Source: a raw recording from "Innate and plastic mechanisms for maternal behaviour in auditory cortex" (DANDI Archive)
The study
Mouse pups away from the nest emit ultrasonic distress calls, and virgin females can learn to retrieve them while co-housed with a mother and litter. The authors imaged calcium in excitatory or inhibitory auditory cortex neurons of female mice during tones, pup calls and altered calls, to ask how much call sensitivity is innate and how experience and oxytocin shape it.

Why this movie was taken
It is one of many recordings, collected to compare responses across stages of co-housing; it was not chosen for what it shows. Mouse NV32 (C57BL/6), a co-housed virgin, was imaged in vivo 48 h after first retrieving pups. Pup calls morphed in tempo (changed interval between syllables) were played; sound times are not stored, so no change can be tied to a call. One grey panel: two-photon imaging of a calcium indicator (not named) in excitatory neurons; a cell brightens as calcium rises with firing. 232 frames, about 0.26 s apart, 0 to 59.14 s in clip time, from raw frames 823-1056 of 1220. Running mean of 3 frames (0.8 s), which blurs fast events; slight smoothing; fixed contrast; enlarged 1.5-fold. No motion or bleaching correction. Scale not recorded; the picture may be rotated or mirrored.

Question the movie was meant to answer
Do excitatory neurons in this field change in brightness while morphed calls are played, and if so which cells, when and for how long?

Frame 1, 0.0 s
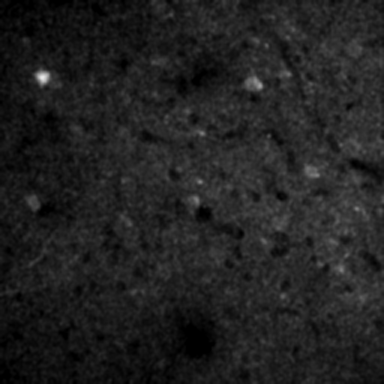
This is a patch of auditory cortex in a living co-housed virgin female, where excitatory neurons carry a calcium indicator. When such a neuron fires, voltage-gated channels admit calcium, the indicator brightens within a fraction of a second, and the signal then fades, typically over about a second or more, as calcium is pumped out or buffered. Excitatory neurons in auditory cortex receive thalamic and local input, held in check by inhibitory cells, and many fire sparsely. The experiment asks whether changing the interval between pup-call syllables alters which of these cells respond.

At this moment most of the population appears quiet. Only a few cell bodies stand out from a dim haze of neuropil, the mesh of fine dendrites and axons, and one compact soma is far brighter than the rest. It may be firing, but it could equally hold more indicator or have chronically high calcium; one frame cannot separate these. A few dimmer somata are probably near baseline, and a thin bright process is likely a labelled neurite. Dark elongated channels are probably blood vessels, which exclude the indicator, while small round gaps may be vessels in cross-section, nuclei or unlabelled cells.

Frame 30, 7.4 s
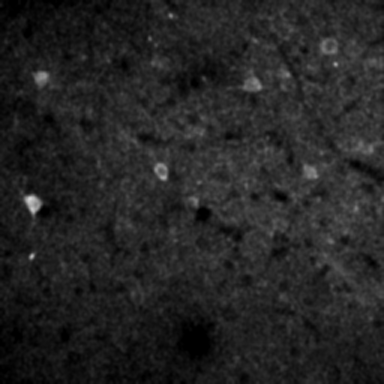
Several excitatory neurons become active in turn, each on its own schedule. Between 6.1 and 7.4 s, the dim soma beside the dark vessel-like gap brightens strongly, peaking near 6.9 s. Two cells that were barely visible then appear as rings: one at the far upper right, almost with it, and one near the centre, about 0.7 s later. The rings suggest that calcium is rising in cytoplasm around nuclei that exclude the indicator. This loose succession could reflect shared input, such as a call, or spontaneous activity; without sound times this stays open. The vessels and steady somata hold their places, which argues against a large focal shift, though a small one could contribute.

The soma that was brightest at the start dims over about 5 s, then begins to recover. It had therefore probably been firing, with calcium clearing slowly, rather than simply holding more indicator. Other neurons fire briefly: an elongated cell beside the right-hand vessel flares at 4.4 s, and the blocky soma below it at 5.6 s. Two spots above the centre, probably cut neurites, light up together near 1.3 s, and a thin neurite shows around 6 s. Most of the population stays dim, consistent with sparse firing.

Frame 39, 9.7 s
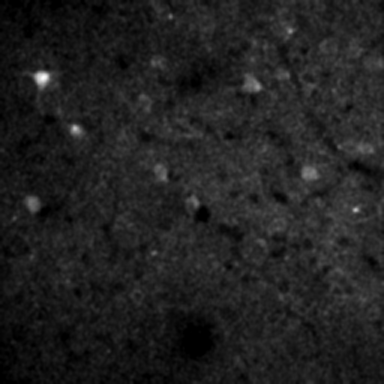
Activity is passing from one set of excitatory neurons to another rather than rising across the whole patch. The soma beside the left-hand vessel-like gap and the two ring-shaped cells now lose calcium: the distant ring is nearly gone by 8.2 s, while the central one peaks near 7.7 s and fades over about 2 s. That is consistent with short bursts followed by calcium clearance. At 9.7 s some somata look more filled and softer, so a slight focal shift may add to the last step of dimming.

Meanwhile, the soma that is probably the one brightest at the start brightens again by 8.2 s and stays high, suggesting renewed, perhaps repeated, firing. Two previously inconspicuous cells light up at about 8.7 s: a ring that largely fades by 9.7 s, and a compact soma that peaks near 9.2 s. Shared input, from sound or local circuits, could recruit both, but so could chance. A spot flaring around 9.0 s is probably a neurite cut in cross-section.

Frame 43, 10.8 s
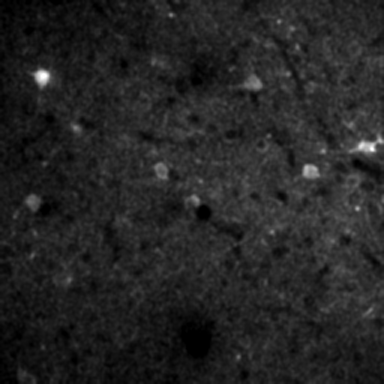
The imaged plane has probably shifted in depth, so this interval mixes real calcium changes with cells moving in and out of focus. Between about 10.0 and 10.5 s, somata that had looked filled become ring-like again, fine neurites and small rings appear, several faint cells vanish and vessel outlines sharpen. This strengthens the earlier suspicion of focal movement, likely from brain motion.

The most striking change is a second flare of the elongated cell beside the right-hand vessel. It was a soft blur until 10.2 s, then became the brightest structure on that side by 10.5 s, with tapering processes that look like dendrites. Refocusing onto a labelled cell could add to this. However, the same cell flared and decayed between 4 and 6 s, and its brightness now keeps building after the outlines have sharpened, so renewed firing is the likelier main cause.

The blocky soma nearby brightens by 10.0 s, before most of the refocusing, and is only slightly lower at 10.8 s, so renewed firing is plausible there too. The compact soma that peaked near 9.2 s keeps fading, consistent with calcium clearance plus defocus. The brightest soma stays high.

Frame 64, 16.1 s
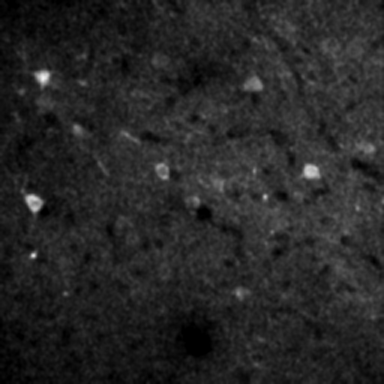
Two neurons on the right fire again almost together before activity reappears on the left. The elongated cell beside the right-hand vessel peaks near 11.8 s and fades until 13.8 s, then rebounds to a second peak at 14.6 s before fading to a faint soma by 16.1 s. The tissue moves slightly near 13.5 s, so defocus may deepen the dip. The rebound nevertheless exceeds the level before it, which favours a new burst.

The blocky soma dims until 13.6 s, then nearly triples by 14.3 s along with a thin process, probably a dendrite, and partly decays. In its earlier flare, at 5.6 s, it followed the elongated cell by about a second, so the two have no fixed timing. The nearby triangular soma barely changes, so these rises look cell-specific. The ring-shaped cell in the upper left-centre lights up again around 13.3 s, and the compact soma below the upper-left cell rises again by 14.6 s. Both had flared near 9 s.

By 16.1 s the soma beside the left-hand gap and the central ring brighten together, probably the pair that rose near 7 s. Shared input could explain the repeat, but so could chance, and a slight focal shift may contribute.

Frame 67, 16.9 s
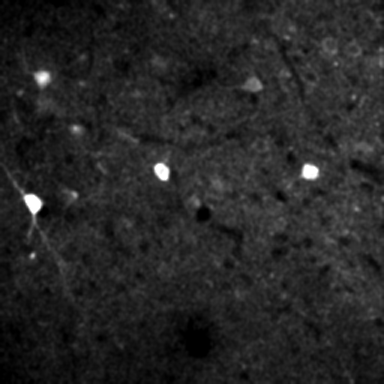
Three widely separated excitatory neurons fire more strongly together: the soma beside the left-hand gap, the central ring and the blocky soma on the right. All three climb from 16.1 to 16.6 s and are at or near the top of the display range by 16.9 s. The left-hand cell and the central ring also rose within a second of each other near 7 s, so this repeat somewhat strengthens the case for shared input, though chance remains possible. The frame averaging hides how abruptly they started.

The left-hand neuron's dendrites emerge as its soma brightens, one process extending outward and a forked pair on the opposite side. Spikes travelling back into the dendrites probably admit calcium there, as in other neocortical pyramidal neurons [PMC5504123], although a depth shift may also bring them into focus: vessel outlines and neurites change, and faint rings appear at upper right. Focus alone explains the three flares poorly, because the triangular soma does not brighten and the upper-left soma has only begun to rise by 16.9 s. A small structure near the left-hand cell also appears, from either cause.

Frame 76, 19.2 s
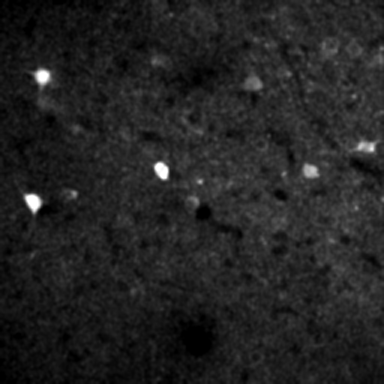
The three neurons that flared together now part ways, and a fourth joins. The upper-left soma climbs from 16.9 s to the top of the display range by 17.7 s and stays there, with processes showing, so it fires about a second after the others. The blocky soma loses calcium over about 2 s, while the left-hand soma and the central cell stay high. The central cell dips slightly near 17.9 s and recovers by 18.7 s, so it probably fires again; saturation hides any such detail in the left-hand soma. The shared rise thus does not mean the same response, even if a common input started it.

The left-hand neuron's dendrites fade mostly by 17.9 s although its soma stays bright. Thin processes generally clear calcium faster, but small changes in vessels and neurites suggest a depth shift could also remove them.

The elongated cell beside the right-hand vessel flares again, rising from a faint blur at 18.4 s to a bright soma with short processes by 18.9 s. The triangular soma barely changes, so renewed firing is likely, with some refocusing possible. A spot beside the blocky soma peaks near 18.2 s and fades; it is probably a neurite in cross-section, owner unknown. The small structure near the left-hand cell is also brightest around then.

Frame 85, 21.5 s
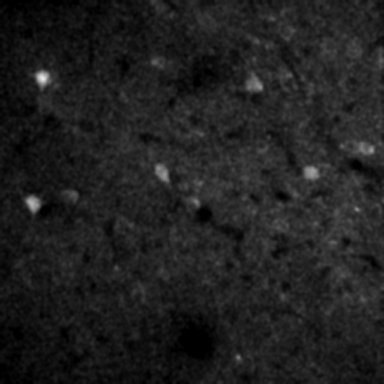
The left-hand soma and the central cell are now coming down from their long shared episode, probably because firing has stopped or slowed and calcium is being cleared. Both are still at the top of the display range at 19.5 s, drop below it by 20.0 s, then fade to mid-brightness by 21.0 s, while the triangular soma barely changes. As they fade, the central cell's dimmer interior returns, as expected when its calcium-filled cytoplasm no longer saturates the display. The similar decline adds little to the case for shared input, because any cell that stops firing clears calcium over seconds and the upper-left soma dims over the same interval. Saturation still hides when the left-hand cell began to fall.

The elongated cell beside the right-hand vessel also dims from 19.5 s, so this flare was brief. The blocky soma holds until about 20.5 s, perhaps through low-level firing, then sinks again. The small structure beside the left-hand neuron nearly doubles in brightness around 20.7 s, probably a second transient of its own because its neighbour is fading.

By 21.5 s several somata change outline together, so a small focal shift probably adds to the last dimming, including that of the upper-left soma.

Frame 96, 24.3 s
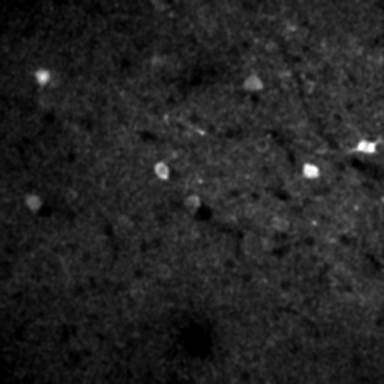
The blocky neuron fires strongly again, and the elongated cell beside the right-hand vessel follows nearly 2 s later. The blocky soma jumps from mid-brightness at 22.0 s to the top of the display range by 22.5 s, when a thin process, probably a dendrite, begins to show. It stays there through 23.8 s, then starts to fall, so it probably fired repeatedly. The upper-left soma also regains brightness at 22.3 s, though returning focus may contribute. The elongated cell, almost invisible at 23.3 s, becomes bright with tapering processes by 24.3 s. The triangular soma stays steady throughout, so firing is likelier than focus alone. A similar lag followed the 16.6 s flare, but the elongated cell led near 4 to 6 s and the two rose almost together near 14 s, so there is no set sequence.

The left-hand soma does not join in and keeps losing calcium, while the central cell stops falling and brightens modestly. This weakens the idea of one input always driving all three.

Two spots above the central cell light up together at 23.0 s and fade by 24.3 s. The same pair flashed together near 1.3 s, so they are probably parts of one neurite crossing the plane.

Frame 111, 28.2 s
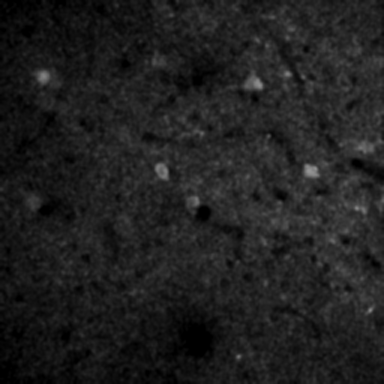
Most of the excitatory neurons that were active are now clearing calcium, but the central cell keeps firing in small bursts. It peaks near 25.1 s, dims, then rises again from 26.6 s to a second, distinct peak at 27.1 s before fading by 28.2 s.

The elongated cell beside the right-hand vessel peaks near 24.8 s, when a long thin dendrite extends from it. The dendrite is mostly lost by 26.1 s while the soma is still fairly bright, and the soma is only a faint blur by 27.6 s. That order fits faster clearance from thin processes, with their large surface for their volume. The fall is spread over about 2.5 s while the triangular soma holds steady, so firing has probably stopped, though vessel outlines sharpen and blur along the way and focus may contribute.

The blocky soma drops quickly until 25.1 s, then declines only slowly, perhaps sustained by low-level firing. The left-hand soma sinks almost into the neuropil and the upper-left soma also dims.

A spot near the triangular soma, probably a neurite in cross-section, peaks near 26.1 s and fades by 26.9 s.

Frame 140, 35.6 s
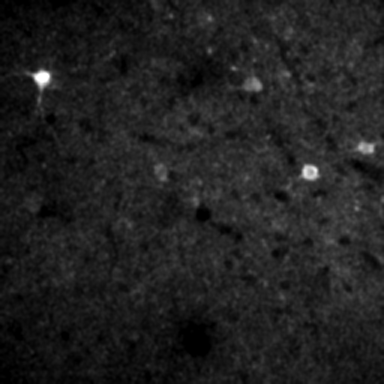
After several seconds of near silence, three excitatory neurons become active again, one after another. From 28.2 to 33.0 s the patch is mostly clearing calcium: the central cell sinks almost into the neuropil by 31.7 s and the blocky soma fades gradually, so any low-level firing there had probably slowed. Only the paired spots above the centre flash weakly, near 30 s, together as before.

The elongated cell beside the right-hand vessel leads, bright by 33.8 s. The upper-left soma follows, climbing from 34.6 s to the top of the display range by 35.3 s with dendrites showing, as expected if strong firing also admits calcium there. The blocky soma comes last, still dim at 35.1 s and bright by 35.6 s, when the elongated cell has already faded somewhat. This reverses the order of the 22 to 24 s flares and repeats that of 4 to 6 s, again arguing against a fixed sequence.

The triangular soma becomes rounder without changing brightness much, and the blocky soma now shows a dark, probably nuclear, centre, so a depth shift may contribute. The central cell's weak return could be either. The left-hand soma stays quiet.

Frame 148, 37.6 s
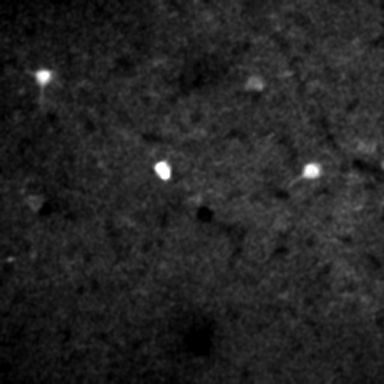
The central neuron now fires strongly, about a second after the blocky soma reaches its own peak. It is a dim ring until 36.6 s, brightens slightly by 36.9 s, and is at the top of the display range by 37.4 s. The triangular soma dims only slightly, so a real calcium rise is far likelier than refocusing. The left-hand soma, which rose with the central cell near 7 and 16 s, returns only faintly, so their pairing is not obligatory; they may share some inputs but not all.

The blocky neuron's calcium keeps climbing until 36.4 s, hiding its dark centre, while a process that is probably a dendrite stands out. By 37.4 s it begins to fall. The elongated cell fades to a blur by 37.6 s, consistent with clearance after its earlier burst. The upper-left soma stays bright, perhaps through continued firing, but its dendrites fade. Softer vessel edges from 37.4 s suggest that a small focal shift contributes to these late losses.

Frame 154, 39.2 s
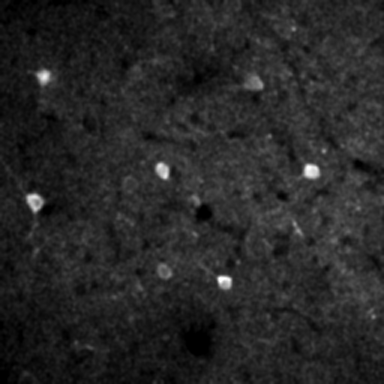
Firing now recruits a different set of excitatory neurons as the central cell clears its calcium. The left-hand soma, faint until 38.4 s, is a bright ring by 38.7 s with dendrites extending from both sides, and changes little afterward. A compact soma in the lower part of the field starts to rise around 38.4 s and climbs to near the top of the display range by 39.2 s, with a thin process, probably a dendrite. Their near-coincident onsets could reflect shared input or chance.

The central cell is already falling by then, so the left-hand cell fires more than a second after it, further loosening their pairing. The blocky soma stays bright although its dendrite is lost by 38.4 s, while the upper-left soma slowly dims.

The triangular soma regains its outline and faint rings appear, so the plane has probably shifted again. Refocusing may explain the weak ring near the compact soma and the short oblique neurite, but hardly the two strong rises.

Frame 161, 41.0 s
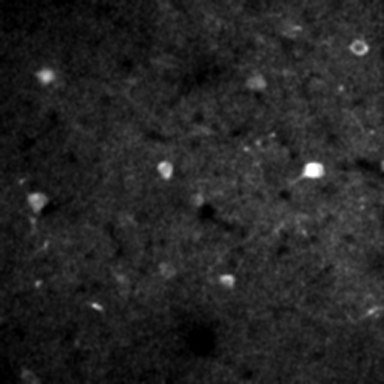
The blocky neuron fires again while the compact lower neuron starts to clear the calcium it gained. Already bright, the blocky soma reaches the top of the display range by 39.9 s and stays there, with a process emerging that is probably its dendrite. New spikes added before its earlier calcium had cleared would explain this.

The compact soma holds its peak until about 39.7 s, then loses nearly half its brightness by 41.0 s. The left-hand soma dims sooner, until 40.5 s, then partly recovers by 41.0 s, so their similar onsets do not lead to matched decays. The central cell brightens slightly near 39.9 s, then declines, so it may have fired weakly again.

Two ring-shaped cells lower in the field are strongest around 39.7 to 39.9 s. The one nearer the compact soma fades quickly and the other more slowly, suggesting short bursts. Another ring, at the far upper right, appears only at 40.7 s and brightens by 41.0 s. The triangular soma rounds, vessel edges soften and the tissue is displaced sideways, so the plane has probably shifted again. That may contribute to the rings, to the left-hand cell's dip and to the row of spots above the centre, probably a neurite, but hardly explains the blocky cell's rise.

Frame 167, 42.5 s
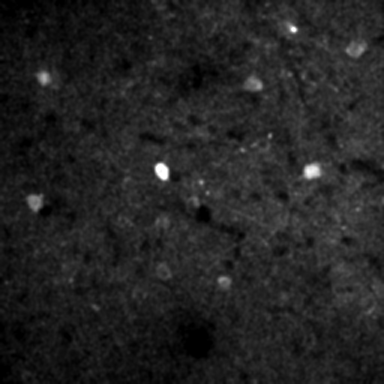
The central neuron fires strongly again as the blocky soma's calcium starts to fall. Its soma was still partly loaded from the flare near 37.4 s. It climbs from mid-brightness at 41.0 s to the top of the display range by 41.5 to 41.7 s and remains near it at 42.5 s, so firing probably continued or calcium is slow to clear. A thin process, probably a dendrite, shows beside it from 41.2 s and is lost by 42.2 s. The triangular soma barely changes, so refocusing is an unlikely cause. A faint cell just below the central one appears from 41.2 s and begins to fade by 42.5 s; with the tissue displaced, it could be firing or merely exposed.

The blocky neuron loses its dendrite first and its soma dims by 42.0 s. Its peak again precedes the central cell's, but the two rose together near 16 s, so the lag is not fixed.

The far upper-right ring peaks near 41.2 s and loses over 40% of its brightness by 42.5 s, consistent with a short burst, though its filled outline suggests defocus too. A faint neurite reaches the row of spots around 41.5 s, supporting their identity as one process. A bright spot at upper right, probably a neurite, turns on at 41.2 s and stays strong through 42.5 s. Changing vessel outlines suggest another small depth shift.

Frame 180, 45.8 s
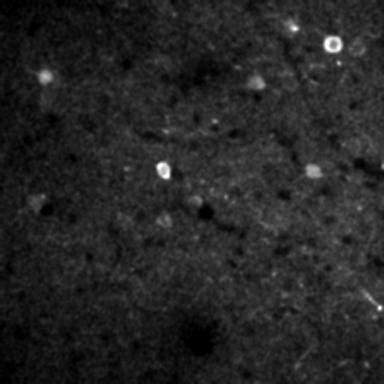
The excitatory neuron at the far upper right, which last lit up clearly near 7 s, now fires much more strongly. Its soma is barely detectable at 44.0 to 44.8 s, a clear ring by 45.3 s and near the top of the display range by 45.8 s, with the indicator filling the cytoplasm around a dark nucleus. The ring beside it brightens only slightly near 45 s and then dims, and the triangular soma barely changes, so refocusing is an unlikely main cause.

Other cells brighten within the same second or so. The upper-left soma nearly doubles between 44.3 and 45.1 s, and the compact lower soma shows a small bump near 44.8 s. The central neuron clears calcium until about 44.3 s, then brightens again through 45.8 s, and the faint cell below it reappears. This near coincidence could reflect shared input, but the tissue is also moving, so the weaker changes may be partly focal. The blocky and left-hand somata keep losing calcium without joining in. A neurite at lower right also appears by 45.3 s and strengthens, though a depth shift could expose it.

One spot in the row above the centre flares alone around 43.0 to 43.8 s. This weakens the idea that the row is a single neurite, unless the activity is local or the plane moved.

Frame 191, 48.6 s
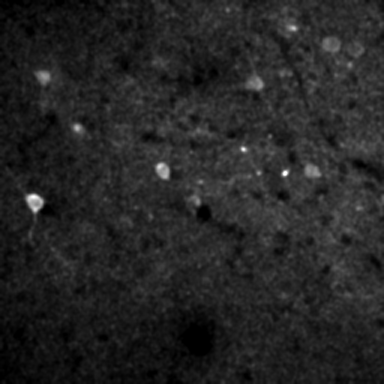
The left-hand neuron fires again just as the central and far upper-right neurons clear their calcium. Its soma is dim through 48.1 s, then by 48.6 s becomes a bright ring around a darker, probably nuclear, centre, with a thin dendrite extending from its base. Somata sharpen slightly at that moment, so refocusing may help reveal the dendrite, but the upper-left and triangular somata barely brighten, so a real calcium rise is likely. As near 39 s, this cell flares while the central one is falling, further evidence that they need not fire together.

The central neuron climbs to the top of the display range by about 46.3 to 47.1 s, then fades steadily. The faint cell below it peaks near 46.6 s and fades as well; it also appeared with the central cell near 42 s, but both times the tissue was displaced, so the plane may explain it. The far upper-right cell falls to about half its peak by 47.4 s, then more slowly; its softened ring suggests that defocus adds to clearance.

Two spots right of the central cell appear by 48.1 s, probably neurites in cross-section, either active or newly in focus. The small body between the upper-left and central somata, which flared near 9 and 14.6 s, brightens steeply from 48.4 s alongside the left-hand soma.

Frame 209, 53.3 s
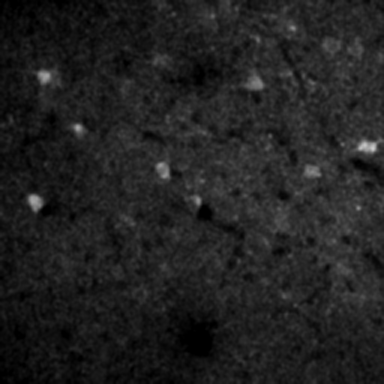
Firing overlaps in the left-hand neuron and the elongated cell beside the right-hand vessel, then outlasts it in the elongated cell. The left-hand soma stays near the top of the display range until about 50.9 s, with calcium hiding its dark centre, then falls to mid-brightness by 53.3 s. Its dendrites are largely lost before the soma dims, consistent with faster clearance in thin processes, though defocus may help.

The elongated cell, barely visible at 48.6 s, is bright with short processes by 50.2 s, dips near 51 s and is bright again from 51.7 s. That suggests a second burst, although a depth shift could cause the dip. The blocky soma stays dim, so here too the elongated cell does not need it to fire first.

The upper-left soma nearly doubles between 48.6 and 49.7 s, then declines slowly. The small body between it and the central cell stays bright from about 49 to 51.5 s, with a slight dip, and then fades alongside the left-hand soma. The central cell flares by 50.7 s and then fades over the same seconds, so several cells sometimes share a time course. Fine neurites right of centre show only around 50.2 to 50.9 s, either active or briefly in focus.

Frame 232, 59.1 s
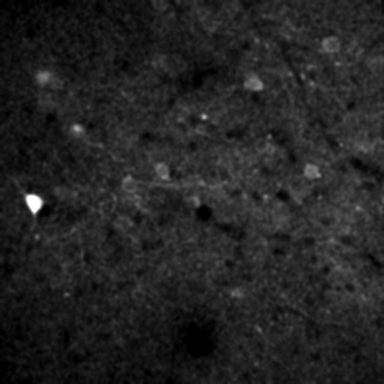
The left-hand neuron ends the recording in a strong, prolonged burst. Its soma clears calcium until 55.3 s, then becomes a bright ring by 56.3 s and saturates the display from about 57 s, with dendrites on both sides. It stays saturated at 59.1 s while the triangular soma is nearly steady, so sustained firing is likelier than refocusing.

Other neurons fire briefly just before it. The elongated cell sinks until 54.8 s and flares again at 55.8 s, and the blocky soma joins almost at once, peaking at 56.1 s; both then decay. A compact lower soma with a process peaks at 56.3 s and largely fades by 57.3 s. It lies beside, but is distinct from, the compact soma active near 39 s, and had lit weakly near 5.6, 12.8 and 16.1 s. These close onsets could reflect shared input or chance.

The small structure beside the left-hand cell brightens until 57.6 s, and the small body above it and the far upper-right ring until about 58.1 to 58.4 s; all then dim. The central cell barely responds, so its link to the left-hand cell is loose. A faint ring with a long neurite is clear left of the central cell by 59.1 s, as it was near 5.4 s, either active or back in focus. Activity thus remains sparse and shifting, with no call assignable.

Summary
Excitatory neurons in this auditory cortex admit calcium when they fire and clear it over the following seconds, so brightness is a slow trace of firing. A few cells repeatedly carried most of the visible activity while most of the patch stayed dim, in line with sparse firing in awake auditory cortex [PMC2214813]. The upper-left soma was bright at the start and fired again from about 8, 17 and 35 s. The left-hand and central cells rose within a second of each other near 7 s and together near 16 s, when the blocky and then the upper-left cell joined them. The elongated cell by the right-hand vessel flared near 4.4, 11.8, 14.6, 19 and 25 s. After a lull (28.2 to 33.0 s), the elongated, upper-left and blocky cells fired in turn at 33 to 36 s. The central cell then peaked near 37.5, 41.7 and 46.3 s, and a far upper-right cell, weakly active near 7 s, at 45.8 s. The left-hand cell fired near 39, from 48.5 to 51 s and from 56 s to the end. The elongated cell flared again around 50 to 53 s and, with the blocky cell, near 56 s. Depth and sideways shifts, largest at 37 to 42 s, probably altered some faint cells and neurites.

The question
Partly. Individual excitatory neurons clearly change in brightness, and focus alone explains the strongest changes poorly because the triangular soma varies by only about 5% throughout. The clearest cases are the left-hand, central and blocky cells (16.9 s against 0.0 and 28.2 s), the central cell (42.5 s) and the left-hand cell (59.1 s). The far upper-right cell stays above half its peak for about 2 s from 45.3 s, whereas the left-hand and central cells stay raised for about 5 s from 16.1 s. Averaging, slow clearance and display saturation blur true firing durations. Without sound times, the movie cannot show that any change is a call response or depends on tempo.

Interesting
1. The left-hand and central cells flared together near 7 and 16 s but mostly separately later. Their brightness is only weakly correlated overall (r = 0.42, not beyond what time-shifted traces give), and in two other recordings of the same field the correlation is 0.19 and 0.02. A stable shared drive is therefore unlikely; an input that varies between recordings, or chance, remains possible. Confidence is high for the changing overlap, low for its cause. Longer recordings with sound times would help.

2. A small body between the upper-left and central somata seems to follow the left-hand cell late in the movie (48.5 to 53 s and 58 s). However, it also flares near 9 and 14.6 s when that cell is fading or quiet, and it is dim at 19 and 39 s when that cell is bright. In the two other recordings it is strongly active with little relation to the left-hand cell (r = 0.23 in both). It is probably a cell or process firing on its own schedule. Confidence is moderate. Volumetric imaging could show what it belongs to.

3. Dendrites often faded before their somata (left-hand cell, 17.9 s; elongated cell, 26.1 s). Faster clearance from thin processes fits, but so do somatic saturation of the display and defocus. Confidence is moderate. Fast multi-plane imaging with a calcium-independent structural label could separate them.

